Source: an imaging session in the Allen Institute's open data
# A resting mouse's visual cortex is busier on a blank screen, and pauses as gratings come and go

A high-contrast moving grating is the classic way to excite visual cortex. In this mouse it mostly did the opposite. Gratings that filled the screen suppressed 47% of the neurons recorded in primary visual cortex (V1) and excited 10%. About 0.2 s after a grating appeared, and again 0.2 s after it vanished, activity often collapsed for a tenth of a second in V1 and the neighbouring lateromedial area (LM) together.

The experiment was built to find signals of surprise, and this background changes how they read. The large response to a missing grating looked like the cortex recovering from the previous one. Unexpected gratings often skipped the first pause, though the largest boost did not depend on this. And over half an hour of repetition, which might be expected to wear responses down, they slowly grew.

## The circuit and the experiment

V1 receives the retina's signal through the thalamus and exchanges dense connections with LM. Theories of predictive coding propose that such circuits learn what comes next and signal departures from it. The simpler rival is that cells tire of what they see often.

The mouse was a four-month-old male, head-fixed on a wheel, with no task. Its neurons carried the fast calcium sensor jGCaMP8s, tethered to ribosomes to keep it in the cell body. The genetic driver, Snap25, labels excitatory and inhibitory neurons alike, so the two cannot be told apart here. A two-photon microscope followed 1,081 cell bodies in V1 and 909 in LM for 73 minutes, at 9.5 frames per second. Each area was sampled at four depths, from about 60 µm, near the border of layers 1 and 2, to about 385 µm, probably near the border of layers 4 and 5. Activity is given as ΔF/F, the percentage rise in fluorescence above a cell's slowly updated baseline.

Gratings lasted 0.37 s and began every 0.70 s. In the 27-minute oddball sequence, one drifting grating, the standard, made up 94% of trials. The rest were turned by 45°, turned by 90°, motionless or omitted, 35 times each. A mixed sequence, shown before and after, held the same events among 14 equally likely directions, so each oddball was four times as common there. Later came a rapid mixed sequence, the standard at irregular intervals, a grating with prerecorded motion, a noise film and small patches.

The mouse hardly ran. It moved the wheel 4% of the time, mostly in short fidgets, so this is a portrait of cortex at rest. Signals specific to the stimulus began within about 0.1 s of its onset, both early and late in the session, which confirms the timing.

## 1. Large gratings suppress more cells than they excite

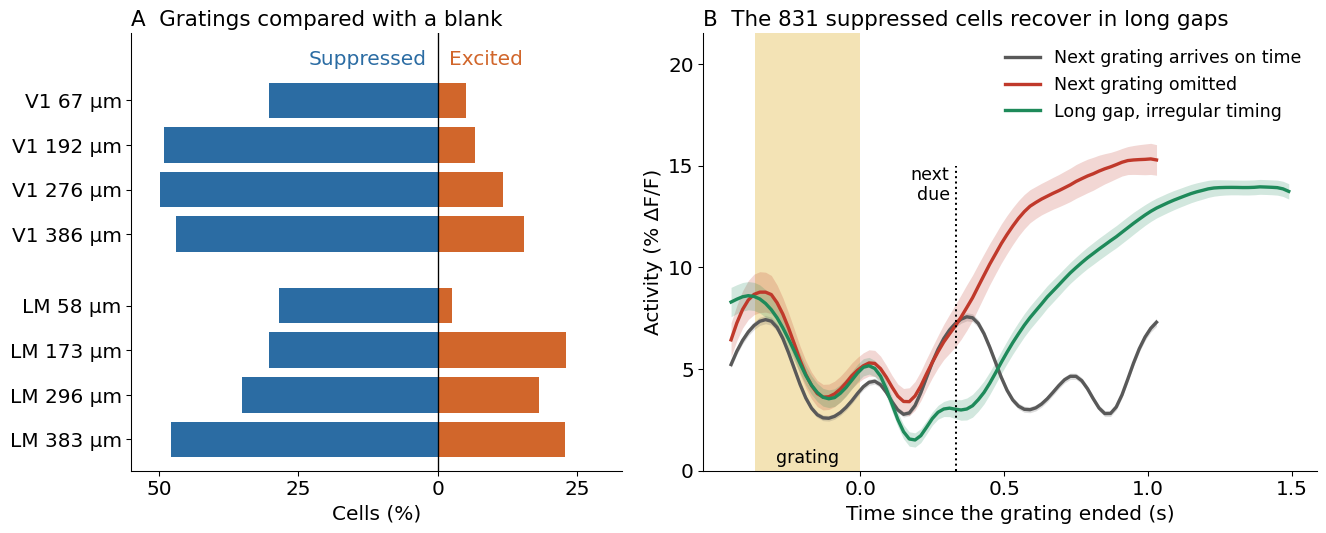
In the mixed sequence, averaged over directions, gratings left V1 at 3.7% ΔF/F, against 7.3% on blank trials, presumably of equal mean brightness. LM was less lopsided, with 36% of cells suppressed and 19% excited. Suppressed cells outnumbered excited ones at all eight sites (panel A; in all figures, yellow marks a grating and error bands are standard errors). Shifting the trial labels in time gave under 1% suppressed cells. Stray light from neighbouring tissue may inflate the counts, but after each cell's surrounding glow was subtracted in full, V1 still had 34% suppressed and 14% excited. Inferred spikes kept the imbalance in V1 but left LM nearly even, at 27% and 24%.

The averages hide a selective minority: 26% of V1 cells and 38% of LM cells rose above the blank level for their best direction. Nor were the 831 suppressed cells blind. A grating patch 20° wide, placed at the right spot, excited 41% of them, and 85% responded repeatably to the noise film.

The probable mechanism is surround suppression. In other work, large patterns recruit somatostatin interneurons that inhibit the cells around them (Adesnik and colleagues, 2012). The patches here also had finer, faster, fainter stripes, so size is not the only possible cause. Either way, a large grating was represented by a minority of cells rising while much of the tissue fell.

## 2. V1 and LM pause together, then rebound

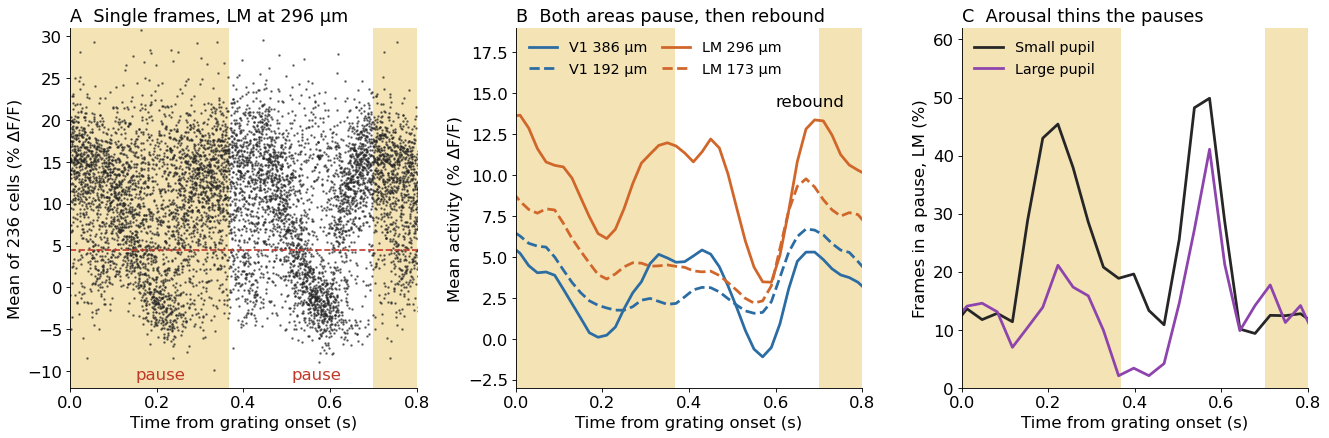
The deeper populations tended to occupy either an active level or a much lower one. Each dot in panel A is one frame from one trial, and two separate low clouds stand out. A pause here means that a population fell below the dashed line, halfway from its blank-screen level to its floor.

In LM at 296 µm, a pause followed 43% of grating onsets and 61% of offsets in the mixed sequence. In V1 at 386 µm the figures were 52% and 58%. When a blank replaced the grating, 16–19% of trials were that low at the time of the onset pause, and on a steady blank screen only about 2% of frames were. Both pauses were deepest about 0.21 s after the screen changed, and the offset dip lasted about 0.11 s. It was measurable in 90% of all cells, or 70% with the surrounding glow fully removed. Under 1% did the reverse.

The two areas tended to pause on the same trials. When V1 paused after an onset, LM did so 69% of the time; when V1 did not, LM paused 14% of the time. Shuffling trials of the same grating gave 46%, so the stimulus alone does not explain the agreement. The pauses came too late to be light leaking from the screen, and they persisted when the wheel was still.

A rebound followed, peaking 0.31–0.33 s after the offset at all eight sites (panel B shows four). In the upper layers, above 200 µm, this was the busiest moment of the cycle: 66% of cells were more active then than at the end of the grating. It peaked just as the next grating was due and could pass for anticipation, but a rebound half as high also came when timing was irregular. In upper LM it was about half again as large after a pause as without one. Upper V1 showed no consistent link.

Electrical recordings have described visually evoked 3–5 Hz oscillations that make mouse visual neurons less responsive (Einstein and colleagues, 2017), and have tied this rhythm to the loop between thalamus and cortex (Nestvogel and McCormick, 2022). Each pause and rebound is probably one cycle of that rhythm, and a shared thalamic source would explain why both areas stop together. This is an inference: the thalamus was not recorded, and the imaging was too slow to follow a 5 Hz rhythm directly.

## 3. The response to an omission looks like hastened recovery

When a standard was left out, 38% of cells became more active than on a normal trial, and mean activity rose from 4.6% to 8.8% ΔF/F. This looks like a large error signal, but three observations argue against it.

First, the rise began before the grating was due and continued smoothly through that moment (first figure, panel B). On normal trials the same rise began and the next grating cut it off. Second, 89% of these cells also rose during long gaps in the irregular sequence, where no particular moment was marked out. The patterns across cells in the two situations correlated at 0.77, where noise would allow about 0.92. Third, the grating-suppressed cells eventually reached much the same level in both: 15% ΔF/F in an omission and 14% in a long gap.

The likely mechanism is suppression wearing off over about a second. Spike recordings from mice performing a task likewise show visual cortex ramping through omissions without a break (Nitzan and Buzsáki, 2025).

Two results do not fit so neatly. Recovery was faster in the regular sequence, reaching halfway at 0.40 s after the offset, against 0.60 s in the irregular one. Over the span of an omitted trial, a long gap therefore produced only about half as much extra activity in these cells. And ten cells, 0.5% of the total, responded more to oddball omissions than to either long gaps or blanks in the mixed sequence. Cells picked this way on half the trials kept their preference on the other half. Both results could reflect expectation. They could also reflect differences in adaptation or slow change, since the sequences ran at different times.

## 4. Turned oddballs get an early boost and often escape the onset pause

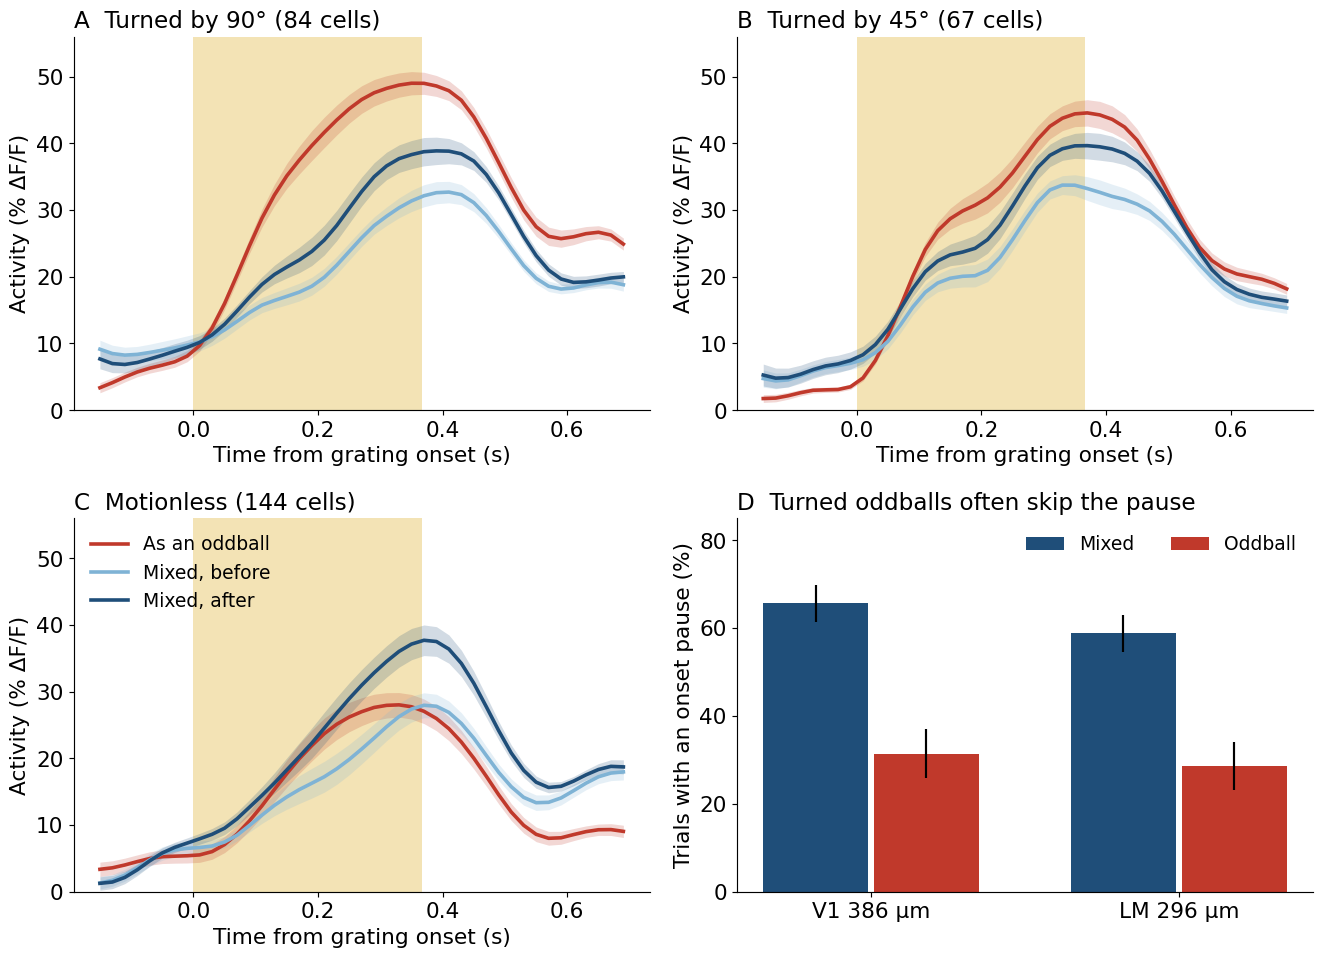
Cells that preferred the 90° grating, identified in the separate rapid sequence, responded 52% more strongly when it was an oddball than in the mixed sequences (95% interval 36–69%). For the 45° grating the gain was 24% (10–40%). The motionless grating gained nothing (−7%; interval −24 to +10%), although it was just as rare. Allowing for pupil size and time in the session barely changed these values, and oddballs did not dilate the pupil. Against the later mixed sequence alone, the 90° gain was 36% and the 45° gain an uncertain 11%.

The 90° gain was already 61% in the first frames of the response, roughly 0.05–0.15 s after onset. It was at least as strong in the three deepest planes (59%) as in the upper layers (29%), though the upper sample was only 18 cells. That differs from electrode recordings in which the oddball signal emerged at 0.15–0.23 s in layers 2 and 3 (Gallimore and colleagues, 2023).

The whole network also treated turned oddballs differently. They set off an onset pause in LM on 29% of trials, whereas the same gratings did so on 59% of trials in the mixed sequence. In V1 the figures were 31% and 66% (panel D). The surrounding standards lay in between, at 38% in LM and 51% in V1. The offset pause was not skipped: in LM it followed 70% of turned oddballs and only 32% of standards.

Among trials without an onset pause, the 45° gain vanished into the noise, while the 90° gain stayed at 47%. A skipped pause could therefore account for the smaller gain, but not for the larger one. Nor is it sufficient, because motionless oddballs also tended to skip the pause.

An early gain that is larger for a larger turn would fit rested inputs. In the mixed sequence, neighbouring directions may tire a cell's inputs, whereas a standard at right angles would leave them fresh. Yet most of the 90° gain remained against the 12 mixed trials with no similar orientation among the previous three, so brief fatigue is unlikely to be the main cause. This session cannot separate slower fatigue from a true prediction error.

A visible oddball also left a wake, clearest after the motionless and 45° gratings. Population activity during the next standard and its gap was 19% below normal, and it recovered by the fourth standard, about 3 s later. Cells that preferred the standard began that trial from a lower level but rose at least as far as usual. The grating-suppressed cells were a third quieter, which suggests some lingering network suppression.

## 5. Responses to the standard tire little, and grow for half an hour

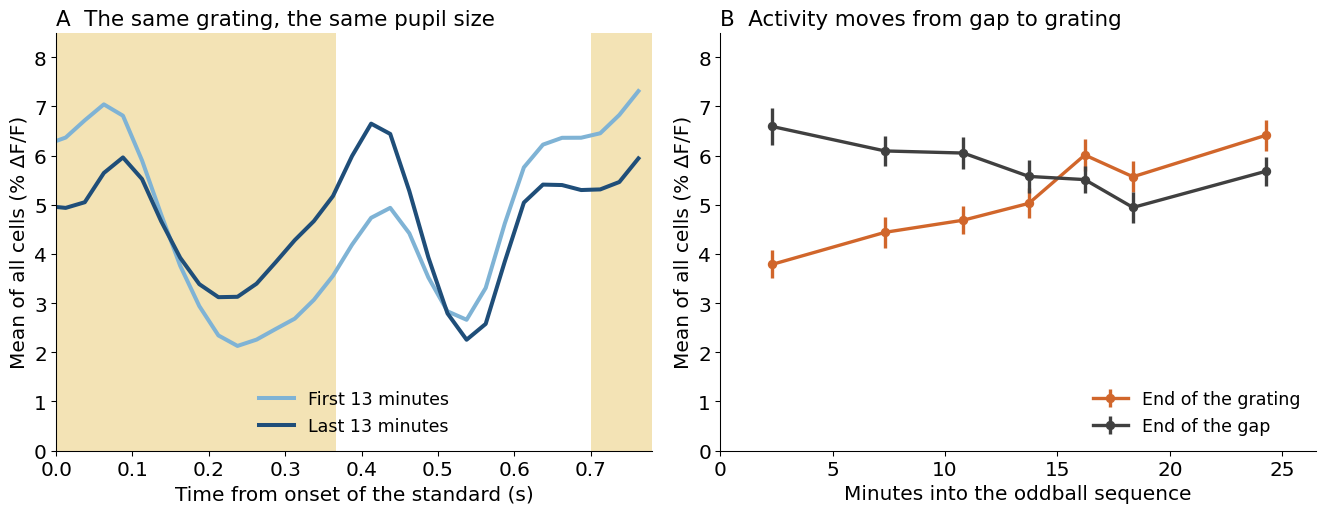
Cells that preferred the standard kept answering it through more than 2,000 repeats. On a baseline held steady across sequences, they reached a level 16% higher than for the same grating in the mixed sequences, but each response began on the tail of the last. The rise from that starting point was 22% smaller, while the margin over blank trials was unchanged (−2%; interval −17 to +19%). Any adaptation was modest.

Between the first and second halves of the oddball sequence, on still trials with matched pupil size, the response of these cells grew by 20%. Across all cells, activity at the end of the grating rose by 38% (interval 23–55%), while activity at the end of the gap fell by 16% (8–23%). The two crossed after about 15 minutes. Total activity barely moved, from 4.4% to 4.6% ΔF/F, and onset pauses in LM fell from 50% to 34% of trials. The cortex was moving its activity out of the gaps and into the gratings.

The shift appeared at all eight sites. Bleaching would not push two moments of the same cycle in opposite directions, and the focus drifted by less than 4 µm.

It would be tempting to say that the circuit had learned the standard, but the growth was not specific to it. From the first mixed sequence to the second, cells preferring the standard gained 30%, and groups preferring ten other directions gained 12–42%. Across all cells, with pupil size matched, the differences between responses to different directions grew by 17%, and trial-to-trial noise by 7%. Fewer pauses cannot be the whole cause, since onset pauses were equally common in the two mixed sequences. My guess is a slow weakening of the inhibition that any large grating recruits, or a change of brain state that the pupil does not show.

## 6. Brief arousals thin the pauses and favour the deep layers

When the pupil was at least 15% wider than its median, onset pauses in LM fell from 42% to 17% of trials (second figure, panel C). They fell to 25% when the pupil was wide but the wheel was still. Offset pauses were more stubborn, falling from 44% to 32%. The upper-layer rebound shrank from 6.3% to 3.9% ΔF/F, while deep activity at the end of the grating rose from 7.3% to 12.8%.

Activity averaged over about 2 s followed pupil size, with a correlation above 0.15, in 42% of cells in the three deepest planes, 15% in V1 at 276 µm and 9% in the upper layers. Much of this belonged to the fidgets, since leaving them out reduced the deep and upper figures to 12% and 1%. Tissue movement could contribute at those moments.

Twelve cells stood out, with correlations above 0.5 over the session. One, in V1 at 276 µm, averaged 8% ΔF/F at rest and 90% when the pupil was widely dilated. Eight of the twelve were suppressed by gratings. This combination resembles the known behaviour of VIP interneurons, which fire with movement and are suppressed by high contrast, but that identity is a guess.

Arousal is known to move thalamus and cortex from rhythmic towards steady firing, which probably explains the loss of pauses. The dominance of suppression may itself depend on rest. With a wide pupil, the advantage of the blank screen narrowed in V1 and vanished in LM, though only 17 blank trials support this.

## 7. The topmost cells are the last to signal direction

Activity differed reliably between grating directions in 86% of cells at 276 µm and deeper, but in only 31% of cells near 60 µm. The gap remained among cells with equally clear signals. In tuned cells, the preference for a direction reached half its final size at about 0.14 s in the deepest plane of each area, at 0.15–0.23 s in the middle planes, in no clear order, and at 0.26 s in the topmost. Weakly tuned cells were slow at every depth, but even the 20 best-tuned top cells took 0.24 s. V1 had no lead over LM that this frame rate could resolve.

A rise in responsiveness with depth has been reported in mouse V1 (O'Herron and colleagues, 2020). The top cells may depend on input relayed through other cortical cells, and some may be layer 1 interneurons. They still joined the rebound, so they followed the rhythm of the network while saying little about direction.

## What this session adds

These results come from one resting mouse, with no manipulation of the circuit and an unknown history with these stimuli. They show a cortex whose answer to a grating depends heavily on shared, fast events: broad suppression, a pause, a rebound and a recovery lasting about a second. At 0.70 s per trial, each grating landed on the rebound from the last. The 90° oddball had a large gain of its own, while an omission took the cortex to about the level of any long blank, only sooner. A useful next test would be to vary the gap while recording the thalamus, to see whether the oddball gain changes when gratings no longer arrive on the rebound.

